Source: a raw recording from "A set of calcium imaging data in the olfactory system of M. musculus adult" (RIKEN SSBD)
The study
In vivo two-photon GCaMP imaging of sensory neuron cell bodies, their axon terminals in glomeruli, and mitral/tufted cells. The collection was made to compare activity during nasal airflow and during odors at several dilutions; this is one recording of many and may be uneventful.

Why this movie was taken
It is an increased-airflow trial (rates unknown) in a living mouse; the same series has odor trials, e.g. benzaldehyde 1:2000. The field is olfactory bulb glomeruli, with signal inferred to be from mitral/tufted cell dendrites; GCaMP variant and genotype are not given. Artificial sniffing, about one cycle per 0.6 s (inferred). Stimulus times were not recorded; onset near 43 s is inferred from sampled trials of the series. Both panels show the same 505 x 24 µm strip, 0.66 µm per displayed pixel. Top: gray fluorescence. Bottom: dF/F against the 36-41 s mean; black no change, red +30%, yellow +80%, white +150% or more, blue -25%, cyan -50%. 253 frames, 0.111 s apart, each the mean of 3 scans, cover 36.0-63.9 s of a 70 s recording. Blurring and averaging limit fine detail; there is no motion or bleaching correction, so drift can mimic dF/F change.

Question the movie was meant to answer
Does calcium signal in this strip change when nasal airflow is increased, and if so where, when and in which direction?

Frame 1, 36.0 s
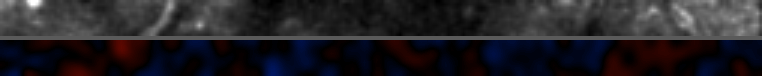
The strip crosses the glomerular layer of a living mouse's olfactory bulb, where the apical tufts of mitral and tufted cells, the inferred source of the GCaMP signal, receive glutamate from sensory axons. Each glomerulus normally collects axons from neurons expressing one odorant receptor. Synaptic input and spikes spreading back into the tuft let calcium in, while periglomerular and other interneurons can restrain it.

From other work, many olfactory sensory neurons also respond to mechanical pressure, so stronger airflow alone could excite the tufts. It could equally recruit enough inhibition to lower their calcium, or affect only some glomeruli. The trial tests these outcomes, with stepped-up flow expected near 43 s.

For now the tufts are at their pre-stimulus baseline under the ongoing artificial sniff. Labelled neuropil is brighter toward both ends, with a few thick, process-like profiles that are probably dendrites, and dim between, perhaps because few labelled dendrites cross the focal plane there. Calcium departs only weakly from the 36–41 s mean, in small patches of both signs that do not fill any recognisable glomerulus. Those patches could be sniff-locked or spontaneous activity, but one frame cannot separate either from noise or slight tissue movement.

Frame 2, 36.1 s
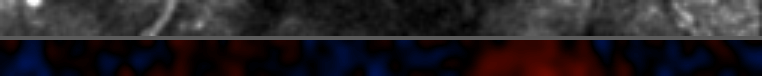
Calcium has risen together across one compact domain of dim neuropil, between the dark centre of the strip and the brighter tissue beyond. The dF/F there went from slightly below baseline (about −2%) to about +7% on average within one 0.11 s step, reaching +10% in places, and the raw fluorescence brightened faintly. The domain is about 70 µm wide, close to the median effective diameter of an adult mouse glomerulus, 78 µm [PMC12686850], and much of its neighbouring neuropil stays mixed, so one glomerulus's tufts are probably being excited together. From other work, sister mitral and tufted cells share sensory input and are linked by gap junctions and glutamate spillover, which would favour such synchrony.

This is well before the expected airflow step, so it is part of the baseline, either sniff-driven or a spontaneous burst. Sniff drive predicts a repeat about every 0.6 s. A brief focus shift remains possible. The weaker positive patch just beyond this domain has faded, as expected of flicker.

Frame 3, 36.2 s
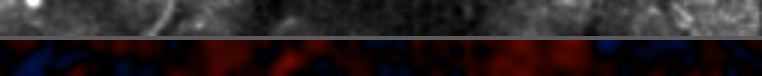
Calcium has now risen in a second group of tufts, on the other side of the dim centre, while the first glomerulus stays active. The new rise covers about 60 µm in two adjacent parts: a diffuse patch at about +4%, up to +8% in places, and a narrower streak at about +6%, up to +12%. They could be one glomerulus or parts of two. The diffuse patch brightens in the raw fluorescence without a sharp outline, as expected of many fine dendrites filling with calcium together. The streak follows a process-like profile, so it may be one thicker dendrite or cell taking up calcium; the labelled processes nearby have not shifted measurably.

The first domain remains elevated at about +7%, so its rise outlasted one time step and is less likely to be single-frame noise. Elsewhere, glomeruli are known to respond at different phases of the sniff, which could explain this lag of about 0.1 s. One sequence cannot show that; a repeat in the same order next cycle would support it. This is still baseline activity.

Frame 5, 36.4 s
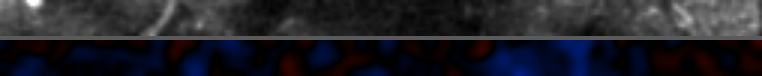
Calcium in the first glomerulus's tufts has fallen as quickly as it rose, probably because excitation paused while pumps and exchangers cleared the ion. The domain was patchy around its mean by 36.3 s and averages about 6% below it now, 10% in places, with slight dimming in the raw fluorescence. Because that mean averages whole sniff cycles, the dip may be the trough of an oscillation; it need not mean active inhibition, though periglomerular GABA release could contribute.

In the second group, the diffuse patch lost its rise by 36.3 s, while the streak held about +6% until then and has only now shrunk to a weak remnant. Nearby labelled processes move by no more than about 0.2 µm over these frames, so tissue shift is a weak explanation; a slower calcium decay in this process is at least as likely, although a small focus change cannot be excluded.

The first domain's swing, about 0.2–0.3 s from peak to dip, suits a 0.6 s sniff cycle, predicting another rise near 36.7–36.8 s. Airflow has not yet been stepped up.

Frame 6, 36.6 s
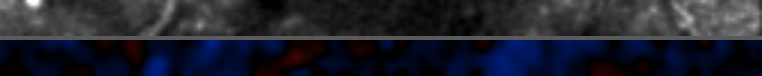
Calcium in the first glomerulus's tufts is still low, about 7% below the mean on average, so the trough has lasted at least two time steps and is unlikely to be single-frame noise. The dip is deepest, about 10%, on the side facing the dim centre, while a strip on the far side has returned close to the mean. Its tufts may be leaving the trough unevenly, though a small focus change could also shift the boundary.

The second group has also dipped, to about 5% below its mean, one time step after the first glomerulus reached its low. Much of the strip elsewhere sits only slightly below its mean. A shared lull between sniffs, with little sensory input while calcium is cleared, would explain this, and the second group's late dip matches its late rise. Brain pulsation moving tissue out of focus is still possible. The streak keeps a weak positive remnant along its process. The first domain's predicted rise at 36.7–36.8 s remains the better test of sniff locking.

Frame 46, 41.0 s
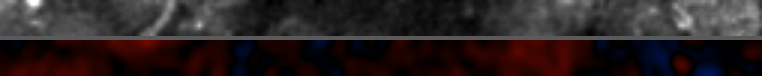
The first glomerulus's tufts cycle steadily around an unchanged baseline, locked to the sniff. Their calcium rose as predicted at 36.7–36.8 s and has repeated every 0.60 s since, swinging between about +8% and −9% averaged over the domain; the latest cycle fell to −9% at 40.8 s and was back at +7% by 41.0 s. Each airflow pulse probably excites these tufts, with pumps clearing calcium between pulses. Labelled processes move by less than 0.1 µm at the sniff rate, so sideways pulsation is a poor explanation, though focus movement is not measured.

The second group follows the same rhythm at less than half the size, about ±4%, and runs roughly 0.07 s behind the first glomerulus. The streak beside it is weaker and later still. The lag seen in the first cycle therefore repeats, as expected if the two receive input or inhibition at different sniff phases; in other work, onset latency is glomerulus-specific [PMC6397951].

Tissue at the end beyond the second group shows no sniff rhythm. It sank about 4–5% near 39 s and has been raised by 4–7% since about 40.6 s, suggesting slow drift or a small tonic change. Near the opposite end, a positive spot lies on a process, where movement is likelier. Airflow is not yet expected to have increased.

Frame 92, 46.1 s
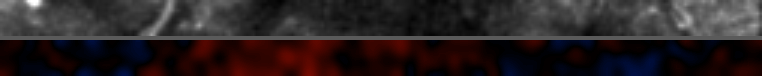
Calcium jumps within one sniff, at 43.8–43.9 s, across about 290 µm of tissue from the curved process through the second group and the dim centre to the far edge of the first glomerulus, so the airflow increase has probably reached the nose. The first glomerulus went from −3% at 43.75 s to +24% at 43.97 s. The second group reached about +24% and the dim centre about +15% one time step later. Tissue at both ends changed little, and labelled processes shifted by less than 0.1 µm, so sideways movement cannot explain the step.

In the first glomerulus the extra calcium is mainly tonic. For three sniffs its troughs stayed near +5% and its peaks near +24%, so the whole cycle moved up about 15% while the swing stayed close to its baseline size, 19–20% against 17–18%. Stronger input arriving before calcium clears would do this. The second group's sniff swing does grow, to nearly twice its baseline size, and still lags by about 0.1 s.

Mechanical excitation of sensory neurons is a likely cause; in other work about half of glomeruli receive airflow-driven sensory input [PMC13116878]. Stronger flow could also bring more ambient odor. The boost is already fading: in the latest cycle the first glomerulus peaked at +21% at 45.7 s and was back at its mean by 46.1 s, with the second group between about +4% and +13%.

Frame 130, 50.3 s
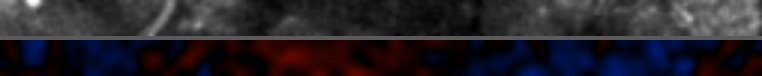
The tonic part of the airflow response is fading while the sniff rhythm continues. Averaged over a sniff, the first glomerulus has sunk from about +9% to +5%, against +14–16% at onset. In the latest cycle it rose from −4% at 49.7 s to +14% at 50.0 s and returned to −4% by 50.3 s. That swing equals the baseline one, so each pulse still delivers similar phasic drive, and what is being lost is the extra sustained calcium. Receptor-neuron adaptation would do this; in other work, glomerular habituation to a 30 s odor was traced mainly to the sensory neurons [PMC4585128]. Growing inhibition is the main alternative.

The second group's sustained rise fades faster, to about +2–4%, but its sniff swing stays above baseline. It peaked at 50.06 s, again about 0.1 s after the first glomerulus. The dim centre and the process within it remain raised, by about 3% and 8%. The curved process drifts sideways by about 0.5 µm over these seconds, so small paired changes along it are movement.

Neuropil just beyond the first glomerulus has fallen since about 46.6 s and is now about 5–8% down through the whole cycle, with a sharp border as its neighbour rises. Inhibition recruited by the active glomeruli could do this; so could a focus change, since slow drift is under way.

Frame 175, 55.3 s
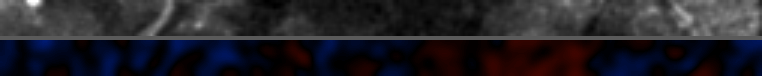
The first glomerulus's tufts still follow every sniff, but almost all of the sustained rise has gone. Their calcium averaged about +10% at 54.7–54.8 s, fell to −5 to −7% by 55.0–55.2 s, and was rising again at 55.3 s. That swing is the same size as at baseline, on a mean raised by only about 2%, so the phasic drive is unchanged and the tufts have nearly adapted to the stronger flow.

The second group has likewise returned close to its mean. It peaks at about +5% at 54.9 s, one time step after the first glomerulus, and the lag has held at about 0.1 s throughout this interval. The dim centre and its process keep small rises, about 2–5%, most evident at 53–54.5 s, so some sustained drive or slow drift remains there. The curved process now sits at its new position, about 0.6 µm from where it started.

Neuropil beyond the first glomerulus stayed about 5% down until 54.7 s, then jumped from −5% to +3% within one time step and has since fluctuated around its mean. Bleaching cannot reverse like that, and the slow sideways drift of nearby processes did not reverse with it. Inhibition ending or a small focus change could explain the recovery. The opposite end is down about 2–5%, slightly more at its bright spot, where drift is a likely cause.

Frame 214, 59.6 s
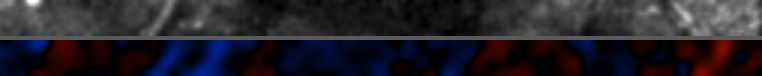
Calcium drops abruptly at about 56.2 s in much of the tissue that rose at 43.8 s, so the airflow has probably just returned to its lower rate. Averaged over a sniff, the first glomerulus went from +2% to −6% within one or two cycles, the second group from near zero to −6%, and the process in the dim centre from +4% to −2%; the dim centre itself fell about 2%. Labelled processes shifted by no more than about 0.1 µm at the drop, and neuropil at the ends did not step down clearly, so neither bleaching nor sideways drift fits. The end time was not recorded, but an odor trial in this same field lasted a similar 12 s, and there too the first glomerulus fell below baseline when the responses ended.

Adapted sensory neurons meeting weaker flow, or inhibition outlasting its drive, would leave such an undershoot. The sniff rhythm continues on top: the first glomerulus went from about its mean at 59.0 s to −13% at 59.4 s and +2% at 59.6 s, a swing slightly smaller than at baseline.

The second group sits below its mean all cycle but still follows the sniff, weakly and about 0.1 s late. Its decreases are sharpest along the displaced curved process, yet the tissue beside it is equally low on average. Neuropil beyond that process rose briefly to +7% at 59.4 s; it has no sniff rhythm, so an opposite sniff phase is unlikely.

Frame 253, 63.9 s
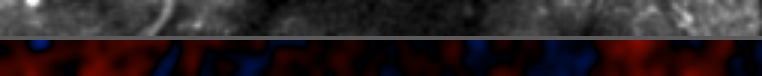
The first glomerulus's tufts still follow each sniff around a lowered mean, and nothing has yet restored them to baseline. Averaged over a sniff their calcium stays about 5–6% down, swinging between roughly +2% and −14%. In the latest cycles it fell to −11 to −12% at 63.5–63.6 s, reached only +3% at 63.8 s, and was slipping back by 63.9 s. The swing is slightly smaller than at baseline. An undershoot lasting more than 7 s suggests slow recovery from adaptation or inhibition; in the odor trial of this field the same glomerulus recovered within about 2 s, so slow drift or a focus change may be prolonging it here. Tissue at the ends is not low, which argues against bleaching.

The second group also stays about 6% down, still cycling weakly and about 0.1 s behind the first glomerulus, until it rises with both ends at 63.8–63.9 s. The ends gain about 3–7% then, which could be shared drive or pulsation.

The trial's clearest response is therefore a step-like calcium rise at 43.8 s in at least two glomeruli and the dim tissue between them, fading over a few seconds and followed by a drop below baseline at about 56.2 s. Sustained inhibition elsewhere remains unproven.

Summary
Sensory axons excite mitral and tufted cell tufts within glomeruli. Calcium enters the tufts with each burst of input and is cleared between bursts, so glomerular calcium can follow the sniff. One domain about 70 µm wide, probably one glomerulus, did this throughout, swinging about ±9% every 0.6 s before the stimulus. A second group of tufts, across the dim centre, followed at about ±4% and roughly 0.1 s later.

At 43.8–43.9 s calcium jumped within one sniff across about 290 µm: by about 15% in the first glomerulus, 14% in the second group and 10% in the dim centre between them, averaged over the sniff. Peaks reached about +24% in the first two. The first glomerulus's swing hardly changed, so its extra calcium was mainly tonic; the second group's swing nearly doubled. Most of the rise faded over 2–3 s, leaving a few percent until 56 s.

At about 56.2 s calcium fell in the same tissue, to about 6% below baseline in both groups, and stayed low until 63.9 s while the rhythm continued.

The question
Yes, with the caveat that flow times were not recorded. Calcium rises at 43.8–43.9 s, close to the inferred airflow step, in at least two glomeruli and the dim tissue between them, and is strongest until about 45.5 s. It falls below baseline at about 56.2 s, probably when the flow returned to its lower rate: an odor trial in this field lasted a similar 12 s. Labelled processes shifted by only about 0.1 µm or less at either step, and the ends of the strip changed little, so sideways drift and bleaching do not explain them. A focus shift is not measured but would have to coincide with both.

Neuropil just beyond the first glomerulus went the other way, about 5–8% down from roughly 47 to 54.7 s. This could be inhibition or focus drift; its recovery came before the 56.2 s drop. One trial with unknown flow rates cannot separate mechanical drive from extra ambient odor carried by the stronger flow.

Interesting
1. The sustained rise faded in seconds while the first glomerulus's sniff swing stayed at its baseline size. Adaptation of sensory neurons or recruited periglomerular inhibition could filter out steady flow but keep the rhythm. I am confident of the decay, not its cause. Imaging sensory terminals during the same step, with and without GABA-B and GABA-A blockers, would help separate them.

2. The drop at 56.2 s overshoots baseline. In the odor trial the first glomerulus also undershot, by about 12%, when the responses ended, but it recovered within about 2 s. An off-response after adaptation or outlasting inhibition is likely, and drift may prolong it here. Confidence is high that the drop is abrupt, moderate that it marks the end of the flow step. Recorded flow, varied step durations and a calcium-insensitive reference fluorophore would test this.

3. The second group lagged the first glomerulus by about 0.1 s in every part of this recording, before, during and after the step. In the odor trial the lag was similar at baseline and lengthened to about 0.15 s during the odor. Stable glomerulus-specific sniff phases would explain it. Confidence in the lag is high, because labelled processes barely move at the sniff rate; its origin, in the sensory input or the bulb, is open. Faster imaging of terminals and tufts together would tell.

4. The dim centre and the neuropil beyond the first glomerulus responded strongly to benzaldehyde in the odor trial, both by about 50% early on, so they are probably separate glomeruli. To airflow one rose about 10% and the other later fell. Airflow sensitivity and odor tuning therefore seem to differ between neighbours; repeated trials would show whether that fall is real.

